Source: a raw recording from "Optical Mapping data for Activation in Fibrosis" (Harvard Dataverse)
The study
Voltage-dye optical mapping of paced atria from 7 animals (3 control, 4 with a history of persistent atrial fibrillation), each paced from four sites, collected to map electrical activation in control and fibrillation-remodelled atria.

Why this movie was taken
It is one of that set, not chosen for what it shows. Left atrial roof (epicardium) of an isolated, perfused goat heart, animal G19013, after at least 6 months of induced persistent AF; any arrhythmia was shocked away before pacing. Dye di-4-ANEPPS; blebbistatin suppresses contraction. Paced from the 'left' electrode (appendage side; may not match screen left): regular S1 train every 500-600 ms, then one premature S2. Stimulus instants are not given; analysis windows from movie start: last S1 beat 57-137 ms, S2 beat 287-437 ms (listed coupling 210 ms, unverified). Left panel: raw fluorescence. Right: same field, -dF/F against the first 40 ms, black -0.4% to white 3.7%, brighter = depolarised, lightly smoothed. Field 17 x 17 mm; 500 frames, 1.98 ms each (6 camera frames averaged), a 0.99 s excerpt of 8 s. Fixed contrast; dim areas are noisy; drift and motion are uncorrected.

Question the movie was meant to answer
Where and when does the mapped tissue depolarise and recover around the S1 and S2 beats?

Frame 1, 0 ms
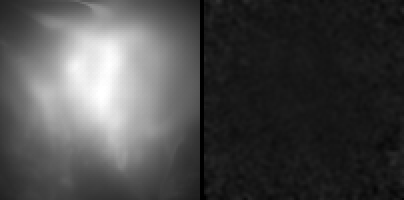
The left atrial roof is a sheet of atrial myocytes, joined end to end by gap junctions and interleaved with fibroblasts and collagen. When the pacing electrode brings nearby cells to threshold, sodium channels open and current passes from cell to cell as a depolarising wave. L-type calcium current then supports a short plateau, and potassium currents repolarise each cell until its sodium channels recover. Di-4-ANEPPS in the membranes reports this voltage, while blebbistatin largely uncouples it from contraction.

After at least six months of induced AF, atria typically have shortened action potentials and refractoriness, and often altered conduction through fibrosis; whether this goat's does cannot be judged yet. The last S1 shows how the tissue conducts when rested; the premature S2 tests how it conducts when some cells may be only partly recovered.

The myocytes now appear to be in diastole, polarised between beats: -dF/F is uniformly near zero, with no wavefront, ahead of the S1 window at 57 ms. This frame is part of its own baseline, however, so it cannot give absolute resting voltage. The uneven raw fluorescence probably reflects dye loading, illumination and surface curvature, and the dimmer margins will report voltage less reliably.

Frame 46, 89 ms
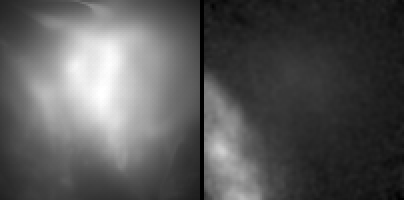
The last S1 beat has reached the mapped roof, and myocytes along one margin are now depolarised. The sheet stayed polarised through at least 59 ms; a faint patch rose near one corner by 75 ms, and by 89 ms a strip reached roughly 11 mm along that margin and about 5 mm along the adjoining one. Sodium current in newly excited cells is probably driving their neighbours to threshold through gap junctions.

The front is continuous and oblique, with resting tissue ahead of it, which fits a wave entering from a pacing site beyond the field. It spread farther along the margin than inward, perhaps through faster conduction along fibres, or because a broad front arrived from outside; conduction velocity cannot yet be assigned. Brighter spots within the strip need not mean higher voltage, as optical amplitude varies locally.

The very weak, diffuse rise in the central roof could be scattered light from deeper excited muscle, or drift or motion; it is not yet a surface upstroke.

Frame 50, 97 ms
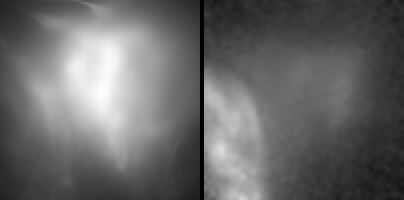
The depolarising wave fills the last resting myocytes in its marginal strip and meets a roof that is already beginning to fire. The upper part of the front advances roughly 1-3 mm, while the strip's lower part ends in a sharp, curved edge about 5 mm in from the margin. Much of that edge is optical, because the inner strip gives a larger signal than the roof outside it. Relative to its own amplitude, the roof just past the edge lags the inner strip by only about 1-3 ms, so this beat shows no clear conduction block there. The edge may still mark an anatomical fold or a boundary between muscle bundles.

Beyond it, the central roof depolarises broadly and almost together, with a somewhat stronger zone toward the far side. The signal climbs steadily to a level still well below the strip's. It is not simply an extension of the strip's front, so another route is probably exciting this region, perhaps deeper muscle whose fluorescence blurs through the surface before breakthrough. The steady growth makes drift a less likely explanation for the earlier faint rise, though scatter and motion remain possible. The outer far-side tissue still appears largely polarised.

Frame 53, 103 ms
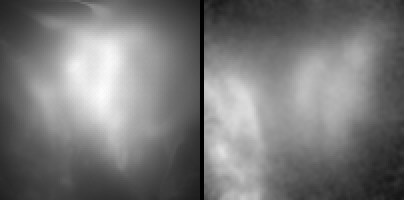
Myocytes in the central and far-side roof now depolarise quickly and almost together. The far-side zone leads by 1-3 ms and a spot at its outer end follows; by 103 ms a band about 4 mm from the strip has caught up. Together these zones span roughly 6 by 8 mm. The tissue between them and the strip gives less signal but is nearly on time. Half-rise falls within about 4 ms across some 9 mm of roof, an apparent speed above 1 m/s, against about 0.3 m/s in the strip, which argues against one surface front crossing the border.

The signal had a slow foot and now climbs steeply. Optical upstrokes sum voltage over depth as well as laterally scattered light (rabbit ventricle, PMC4400155), so a deeper bundle firing under much of the roof and then reaching the surface fits better than lateral spread alone. A broad wave arriving around the border by another path remains possible. The elongated zones may follow muscle bundles, though uneven depth or dye signal could also shape them.

The strip's upper border is blurring as neighbouring cells depolarise, while the outer far-side and lower tissue stays mostly polarised.

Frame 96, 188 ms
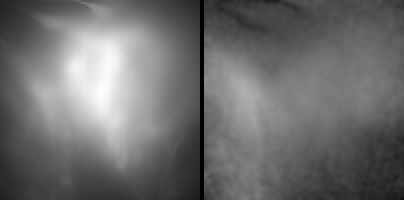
The S1 wave finishes exciting most of the mapped roof, and the myocytes then repolarise gradually. By about 113 ms the central and far-side tissue has risen nearly to the strip's level and the tissue between them has depolarised too. The outer far margin fills in by about 131 ms, so that region was activated late. The upper margin and lower far corner stay weak; they may be poorly excited or simply give little optical signal.

From about 115 ms the signal declines with no obvious flat plateau, probably as potassium currents outweigh fading calcium current. That triangular shape is no sign of AF remodelling in itself: two control goats in this data set show it equally, and blurring over depth would round off a short plateau. The strip, although excited early, is not ahead in recovery. At 188 ms the outer strip and the roof each keep roughly half of their peak signal, and the strip's inner border about 63%, which suggests slower recovery there.

Much of the roof remains above baseline at 188 ms, suggesting incomplete recovery. Thin dark lines growing along an upper edge suggest slight motion, so exact recovery times are uncertain.

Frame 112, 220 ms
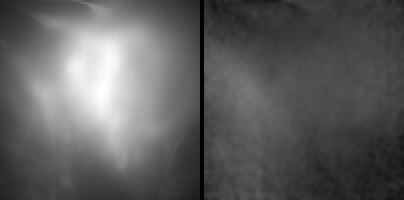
The S1 action potential is now well into its late repolarisation: potassium currents are probably still drawing the myocytes back toward rest, and their sodium channels can recover as voltage falls. The central and far-side roof loses roughly half of its remaining signal over these 32 ms, smoothly and with no new upstroke. No recovery front sweeps across. The cells fade almost together, perhaps because gap-junction coupling evens out neighbouring voltages, though optical blurring would do the same.

The strip's inner border remains the most depolarised by signal, although it was excited before the central roof. It also appears to keep a larger share of its earlier signal, which modestly favours locally longer action potentials over amplitude alone, but drift or motion could mimic this. Such a difference could leave uneven refractoriness for S2.

The dark lines along the upper edge weaken, suggesting slight residual contraction relaxing. Most of the roof is still above baseline about 115-130 ms after activation, so full recovery is not yet shown.

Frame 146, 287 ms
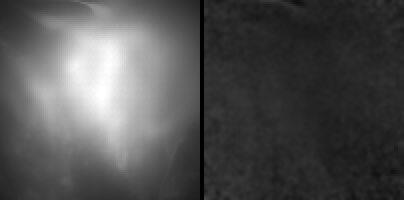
The mapped myocytes finish most of their repolarisation from S1, so the roof is close to its diastolic voltage as the S2 window opens. Inward rectifier and other potassium currents probably complete this return. The fall is steepest before about 253 ms and then tails off, and by 287 ms about 7-14% of the peak signal remains, with no S2 wavefront yet.

Recovery is not simultaneous. From half-rise to 80% recovery takes about 130-145 ms in the central and far-side roof, but about 160 ms along the strip's inner border and 170-180 ms in the outer strip. Because each region is scaled to its own peak, larger optical amplitude is a poor explanation, and action potentials are probably longer across the whole strip side; motion could still affect the tail. In two control goats the same interval is about 110 ms, so this tissue shows no AF-type shortening by that comparison.

Low voltage does not guarantee full excitability. The strip side's sodium channels have had the least time at rest, so S2 may conduct more slowly or block there, if it arrives soon.

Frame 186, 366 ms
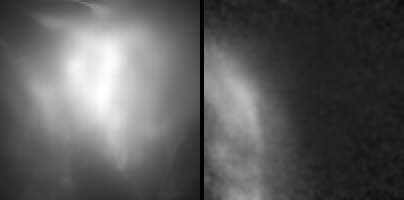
The premature S2 wave now excites the same marginal strip as S1 but stops at a curved line close to the earlier edge, and this time the central roof has not followed. The roof stays polarised through 301 ms, with at most a hint at the margin by 313 ms. A patch of myocytes there depolarises by 327 ms, the front reaches the border, about 5 mm in, by roughly 346-352 ms, and the strip's lower corner fills as late as about 355 ms.

S2 crosses the strip at roughly 0.2 m/s against 0.3 m/s for S1, probably because partly recovered sodium channels supply less current to neighbouring cells. The strip also reaches only about 60% of its S1 signal. Smaller premature action potentials could explain that; so could excitation of a superficial layer above deeper muscle that is still at rest. A halt where S1 showed an optical edge favours a structural cause, such as fibrosis or a gap between bundles, that prematurity makes harder to cross.

Only a faint glow extends about 2 mm past the border, perhaps scatter, electrotonic spread or deeper excitation. S1 was steeply exciting the central roof about 28 ms after first appearing; S2 has not at about 40 ms, so the route beneath or around the border is delayed or blocked. Which of these remains open.

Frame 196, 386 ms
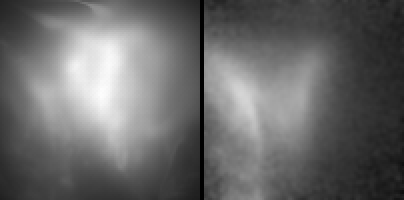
The central roof now follows S2, so the route past the border is delayed rather than fully blocked. The inner strip fired at about 348 ms, but roof only 1-2 mm away reaches half of its rise at about 371-375 ms. Crossing that short gap takes over 20 ms, an apparent 0.05-0.07 m/s. The front then moves on at about 0.25 m/s to lie some 4 mm past the border by 386 ms. Its upper end runs farthest, giving an oblique front. A delay so local fits a weak junction, where partly recovered sodium channels must excite poorly coupled or fibrotic tissue, although a detour through deeper muscle could also look slow.

The order differs from S1: the band nearest the border leads now, while the far-side zone that led S1 remains largely polarised. S2 may therefore be crossing locally or surfacing nearer the border. The signal also rises gradually in place, so a deeper contribution remains plausible.

Behind the front the outer strip is repolarising, but its inner border is still gaining signal, from about 65% of its S1 level at 358 ms to about 80% now. This second step coincides with the roof firing. Light from neighbouring or deeper muscle could add it, or the roof may be passing depolarising current back.

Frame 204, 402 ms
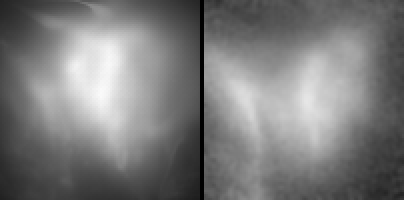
The S2 wave, past its slow zone, recruits the far-side roof. First, myocytes in a band about 3-4 mm beyond the border complete their rise, becoming the most depolarised tissue by signal by about 394-398 ms. From its upper end a tongue of depolarisation runs outward, and between 396 and 402 ms the tissue beside and below it rises too. The leading edge gains roughly 5-6 mm in 16 ms, an apparent 0.3 m/s. That is little faster than the 0.25 m/s just past the border, so the slowing is concentrated in the 1-2 mm at the border itself. Better coupling or longer recovery beyond it could explain this.

The sequence now runs from the central band to the far side in order, unlike S1, whose roof fired almost all at once. The input that gave S1 its broad, early roof activation has therefore probably failed or been delayed. Far-side tissue follows over about 10 ms, which ordinary conduction along the roof can explain, although a deeper contribution remains possible.

The outer far margin and lower far corner stay weak. A faint rise across nearly the whole field may be scatter or motion rather than excitation there.

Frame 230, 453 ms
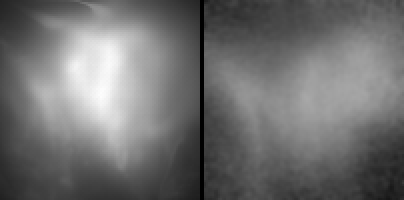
The S2 wave completes its crossing by exciting the outer far-side roof, while tissue behind it is already repolarising. Far-side myocytes finish their rise by about 410 ms, and depolarisation reaches most of the outer margin by about 420-428 ms. That margin was therefore late rather than unexcitable, as the 402 ms view had left open. S2 needs roughly 100 ms from its first trace to fill the field, against about 55 ms for S1. Timed by half-rise over most of the field the contrast is stronger, about 73 ms against 20 ms, with over 20 ms of the extra delay arising at the border.

From about 410 ms, potassium currents probably dominate. The strip fades first, then the central band loses its lead, so by 453 ms the far side is equally or more depolarised. Recovery now largely follows activation order; unlike after S1, the inner border does not outlast the central roof, probably because that roof fired so late.

The lower far corner gains only about 0.3% with the beat, which scattered light could supply, so its own excitation cannot be judged.

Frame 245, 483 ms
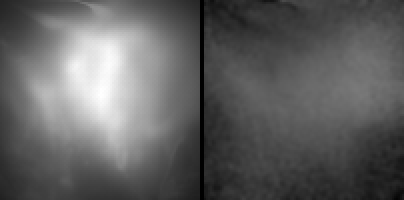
The myocytes continue to repolarise from S2, with potassium currents probably still dominating, and no new upstroke appears. The far-side roof, excited last, remains the most depolarised by signal but loses roughly 35-40% in 30 ms. The fading is smooth, without a sharp recovery front.

Recovery still follows activation order: at 483 ms the outer strip keeps about a fifth of its peak signal, the inner border a third and the far side half. The spread in recovery is narrower than that in activation, however. The inner border fired roughly 35 ms before the central roof yet is only slightly below it, so action potentials again look longer on the strip side, as after S1. The border's second rise while the roof was firing also prolongs its signal, whether by scattered light or by current fed back from the roof, so the border alone cannot be called slower here.

Thin dark lines return along the upper edge from about 473 ms, as they did after S1. Their repetition suggests slight contraction following each beat despite blebbistatin, so exact repolarisation times near that edge remain uncertain.

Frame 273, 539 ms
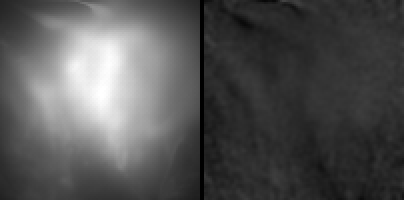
The myocytes finish most of their repolarisation from S2, and the wave ends without re-exciting the mapped roof. Recovery passes in activation order: the outer strip has lost 80% of its peak signal by about 483 ms, the inner border by 503 ms, the central band by 515 ms and the far side by 531 ms, leaving a nearly even, low level by 539 ms.

From half-rise to 80% recovery takes about 155 ms on the strip side and 130-135 ms in the central band and far side, against 160-180 ms and 130-140 ms after S1. The regional difference therefore repeats. The roof's action potentials are hardly shortened by prematurity, perhaps because they fired so late after S1; the strip's look somewhat shorter, but its smaller, stepped signal makes that less certain.

Slow conduction and uneven recovery can favour re-entry, yet no wave returns to the strip, perhaps because its path was too short or still refractory. Dark lines at the upper edge persist, so beat-linked motion probably still affects the last part of the tail.

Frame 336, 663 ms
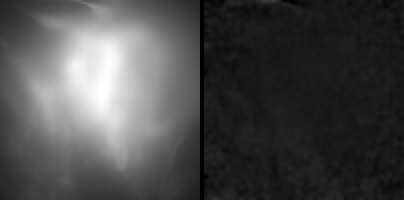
The myocytes complete the last of their repolarisation from S2 and settle into diastole, where inward rectifier current probably holds them near rest. The far-side roof loses its remaining faint signal mostly by about 580 ms, and -dF/F then stays nearly flat, close to its starting level. Counting this low tail, recovery to 90% there takes about 160 ms from half-rise, although slow relaxation could exaggerate the tail.

A trace of the ridge at the strip's inner border lingers to about 580-602 ms beside dark motion lines, so its latest part is weak evidence for longer action potentials. Those lines fade by about 642 ms, well after voltage recovers, as expected if slight residual contraction relaxes after calcium falls.

No new wave appears for about 340 ms after S2's first trace, longer than the roughly 240-250 ms between the S1 and S2 arrivals. S2's slow conduction therefore did not start sustained re-entry in this roof.

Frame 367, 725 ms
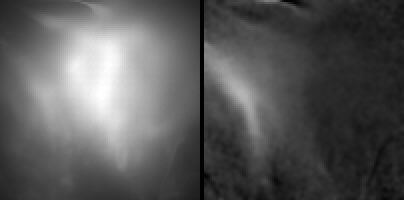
A new beat now reaches the roof from diastole, and it takes a different route from S1 and S2. Myocytes along the strip's inner border, and in the tissue above it, begin depolarising by 715 ms and pass half of their rise at about 718-722 ms, almost together over nearly 4 mm. From there depolarisation runs down the border at roughly 0.5 m/s, lengthening a narrow ridge. The ridge stands out partly because its optical amplitude is large; the upper roof beside it rises almost as early for its own amplitude. The outer and lower strip, which both paced waves excited early, stays largely polarised.

The wave therefore probably enters across the upper margin as a front already some millimetres wide. The border that held up S2 lies along its path and can be excited early itself. It may be a distinct muscle bundle, since a matching streak shows in the raw fluorescence and conduction follows its length.

The altered route suggests a spontaneous beat, perhaps sinus or ectopic, rather than the same pacing site. Arrival roughly 390 ms after S2 makes simple re-entry unlikely, though a hidden circuit outside the field is not excluded. Motion streaks grow from about 673 ms, before the upstroke, unlike after S1 and S2, so muscle elsewhere, atrial or ventricular, probably contracted first and tugged this tissue.

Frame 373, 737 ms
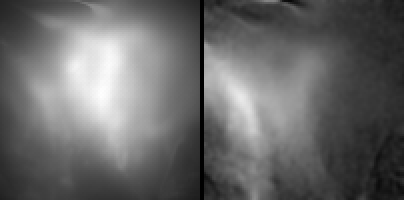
The new beat spreads from the ridge both ways, back into the outer strip and onward into the central roof. Ridge myocytes continue their upstroke, and from about 729 ms tissue on their outer side follows, with depolarisation reaching roughly 2 mm into the strip by 737 ms, an apparent 0.2-0.3 m/s. S1 and S2 crossed this strip the other way, so a different source now looks more likely. On the roof side the wave covers about 2.5 mm in some 8-10 ms, a similar 0.25-0.3 m/s. Coupling therefore looks no poorer toward the roof than toward the strip.

The signal again steps down sharply across the border, but now that step mainly reflects the ridge's larger optical amplitude. The delay of over 20 ms that S2 met there is absent. That weakens the idea of a fixed, complete barrier and favours a junction that passes a rested wave but holds up a premature one.

The central roof rises broadly, with a brighter band about 3-4 mm away and an arm toward the upper far side. Its slow onset leaves room for deeper excitation or scatter as well as lateral conduction. The outer far side remains largely polarised.

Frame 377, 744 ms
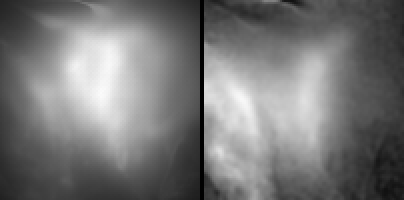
The new beat nearly finishes exciting the strip while its front moves on through the central roof. By 744 ms a band of myocytes about 4 mm beyond the border, some 7-8 mm long, outshines the tissue between, which is still weaker just past the border. That tissue nevertheless passed half of its own rise first, at about 730 ms against 737 ms in the band, so the band gives a stronger signal rather than an earlier one. Its upper end extends obliquely outward by about 2-3 mm, while the outer far margin is only beginning to rise.

This is the central band that also led the roof in S2. The order, border then band then far side, matches S2 and differs from S1, in which most of the roof fired within a few milliseconds. Rested or premature, a wave coming from the border can thus travel outward through this roof, and only S1 shows signs of a separate broad input, perhaps from deeper muscle.

In the outer strip a lower patch brightens where signal was strong in S1 too. Half-rise runs from the ridge to the outer margin over roughly 20 ms, with the lower outer corner last, so spread from the ridge explains it without a second entry.

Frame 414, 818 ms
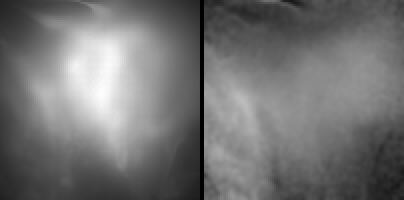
The new beat finishes exciting the far-side roof, and the myocytes then repolarise. From about 737 to 748 ms the front crosses roughly 5 mm from the central band to the far side, an apparent 0.4-0.5 m/s against about 0.3 m/s for S2 on the same path, and by about 768 ms it reaches much of the outer margin. Filling the field takes about 50 ms, close to S1 and half of S2. This wave followed a long diastole, which supports incomplete recovery of excitability, probably of sodium channels, as a main cause of S2's delay. Most of that delay arose at the border, which held S2 for over 20 ms but this wave for less than 10 ms, although the entry differs.

From about 768 ms the signal falls smoothly, again without a clear plateau. The central band loses its lead over the far side by about 806 ms, so recovery within the roof roughly follows activation. The ridge does not: it fired first yet remains brightest at 818 ms, keeping about 70% of its peak against 58-65% in the roof. Its persistence after waves from different directions favours intrinsically longer action potentials, though motion could contribute.

The lower far corner shows only a small, late rise of about 0.5%, which may be scatter or motion.

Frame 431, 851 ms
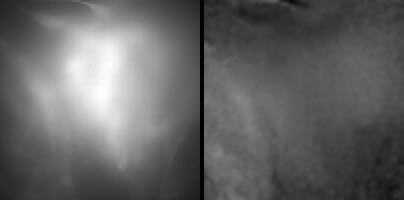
The myocytes carry on repolarising from the new beat, probably because potassium currents now exceed the waning calcium current, and no further wave enters. The far-side and central roof lose very roughly 40-45% of their signal in 33 ms, fading together without a recovery front. The central band is slightly lower than the far-side zone at 851 ms, so recovery there still loosely follows activation.

The strip side again departs from that order: the ridge remains the most depolarised tissue by signal about 130 ms after firing, beside a fainter band just across the border, and the outer strip also stays above the roof. The outer strip fired some 20 ms after the ridge this time, yet both now keep about 47% of their peak, against roughly 32-38% in the band and far side. Slow repolarisation therefore seems to belong to the whole strip region rather than the ridge alone. Scaling to each peak removes simple differences in optical amplitude, but motion could still hold the signal up, since dark lines persist at the upper edge.

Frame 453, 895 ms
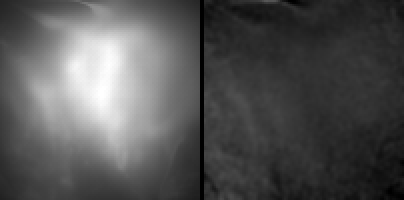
The myocytes bring the new beat close to its end, as potassium currents, probably with a growing inward rectifier share, return them toward rest. The far-side and central roof loses most of its remaining signal by about 887 ms and sits just above baseline at 895 ms, with the band and far side keeping 11-14% of their peak. From half-rise to 80% recovery takes about 140 ms in the band and far side, as after S1, so the changed route has not obviously altered how long these cells stay depolarised. The whole roof fades together, with no recovery front and no new upstroke.

The outer strip and the ridge both still keep about a fifth of their peak at 895 ms. The ridge, about 175 ms after its upstroke, is roughly 15 ms later than at the same stage after S1. The repeated slow recovery favours a stable property of the strip side, but motion could add to the excess. Dark lines at the upper edge persist, so slight contraction probably outlasts the voltage signal, as after S2.

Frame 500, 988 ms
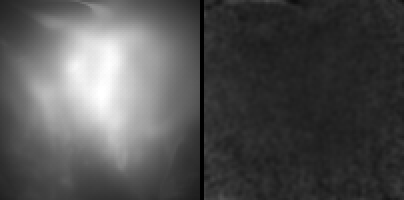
The myocytes complete repolarisation from the third beat and return to diastole, where inward rectifier current probably holds them near rest. The roof loses its small remaining signal mostly by about 927-942 ms, and -dF/F is then nearly flat and close to its starting level, so baseline drift over the movie was small.

The ridge and outer strip stay faintly raised at 911-927 ms and come within about 0.2% of the roof by 942 ms. The ridge reaches 90% recovery roughly 210 ms after firing, somewhat later than the 200 ms or so after S1. The strip side has thus been the slower region, for its own activation time, in all three beats, though motion could exaggerate its tail.

No new wave is clear by 988 ms, about 270 ms after this beat arrived. The signal rises by about 0.1% over the last 20 ms, most in the dim margins and with no front, which is no larger than the wobble between earlier beats. The third beat thus started no rapid repetitive activity here, though the recording ends too soon to identify its source or rhythm.

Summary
Atrial myocytes pass depolarisation to one another through gap junctions, then repolarise through potassium currents; the dye reports this voltage. The roof began polarised. S1 appeared at one margin by 75 ms, crossed a marginal strip at about 0.3 m/s and reached its inner border, about 5 mm in, by 97 ms. The roof beyond fired almost at once, at 97-101 ms over some 9 mm, probably with help from deeper muscle, and activation was nearly complete by 131 ms. Most tissue recovered by 230-265 ms, the strip side last.

S2 appeared at about 313-327 ms, reached the border at 346-352 ms with only about 60% of the strip's S1 signal, and was held there for over 20 ms. It then crossed the roof at about 0.25-0.3 m/s, reaching the outer margin by 420-428 ms. By half-rise, crossing most of the field took about 73 ms against S1's 20 ms. Recovery was largely complete by 539 ms, with a tail to about 580 ms, and no re-entry followed.

A third beat, from 715 ms, entered along the border and upper margin and spread both into the strip and outward through the roof. It filled the field in about 50 ms without a long delay at the border, and recovered by about 927-942 ms.

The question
The movie answers this fairly well for activation. By half-rise, S1 excites the outer strip (about 81 ms), the inner border (94-97 ms), the central and far-side roof together (97-101 ms), then the outer margin (about 107 ms). S2 excites the outer strip (325 ms), the border (348 ms), the roof just beyond (371-375 ms), the central band (385 ms), the far side (396-401 ms) and the outer margin (about 406-410 ms). Recovery is less certain. Eighty per cent recovery after S1 comes at about 232-246 ms in the roof and 251-263 ms in the strip and border; after S2 it comes at about 483 ms in the outer strip, 503 ms at the border and 515-543 ms across the roof. Motion, scattered light, summing over depth, the poorly sampled lower far corner and unknown stimulus times limit precision.

In two control goats of this data set, S1 and S2 each cross most of the field in about 8-10 ms, even with S2 arriving only about 180 ms after S1, against about 244 ms here. Their optical action potentials are equally triangular and shorter (about 110 ms to 80% recovery, here about 150 ms). So slow premature conduction, not shortened or triangular action potentials, sets this goat apart, but fields and electrode positions may differ, and so few animals cannot show what AF remodelling caused.

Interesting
1. The border delays S2 by over 20 ms within 1-2 mm, yet S1 and the rested third beat show no such delay. The sharp step in signal there in all beats is partly optical amplitude, so it is not itself evidence of block. A weak junction between bundles, failing only when excitability is incomplete, could explain this. In humans the roof has two overlapping muscle layers, in some patients separated by fat (PMC11993803). I am fairly confident of the S2 delay, less of its cause. Endocardial mapping, S2 at several couplings and sites, and registered histology would test it.

2. S2's strip signal stops at about 60% of S1, and the inner border then takes a second step up as the roof fires. A superficial layer firing before deeper muscle could do this, as could smaller premature action potentials plus scattered light. I am confident of the steps, unsure of the layers. Transmural electrodes or microelectrodes would test it.

3. The whole strip side, not only its border, takes roughly 20-40 ms longer from upstroke to 80% recovery than the central band and far side in all three beats. Locally longer action potentials could make refractoriness uneven. I am moderately confident, since the comparison is scaled to each region's peak, but motion could exaggerate it. Ratiometric or motion-corrected mapping and local refractory-period measurements would test it.

4. The third beat takes another route, about 390 ms after S2, with motion beginning by 673 ms. It could be sinus or ectopic. A different route is likely, but its source is unknown. The pacing log, electrograms elsewhere and the full 8 s recording would help identify it.

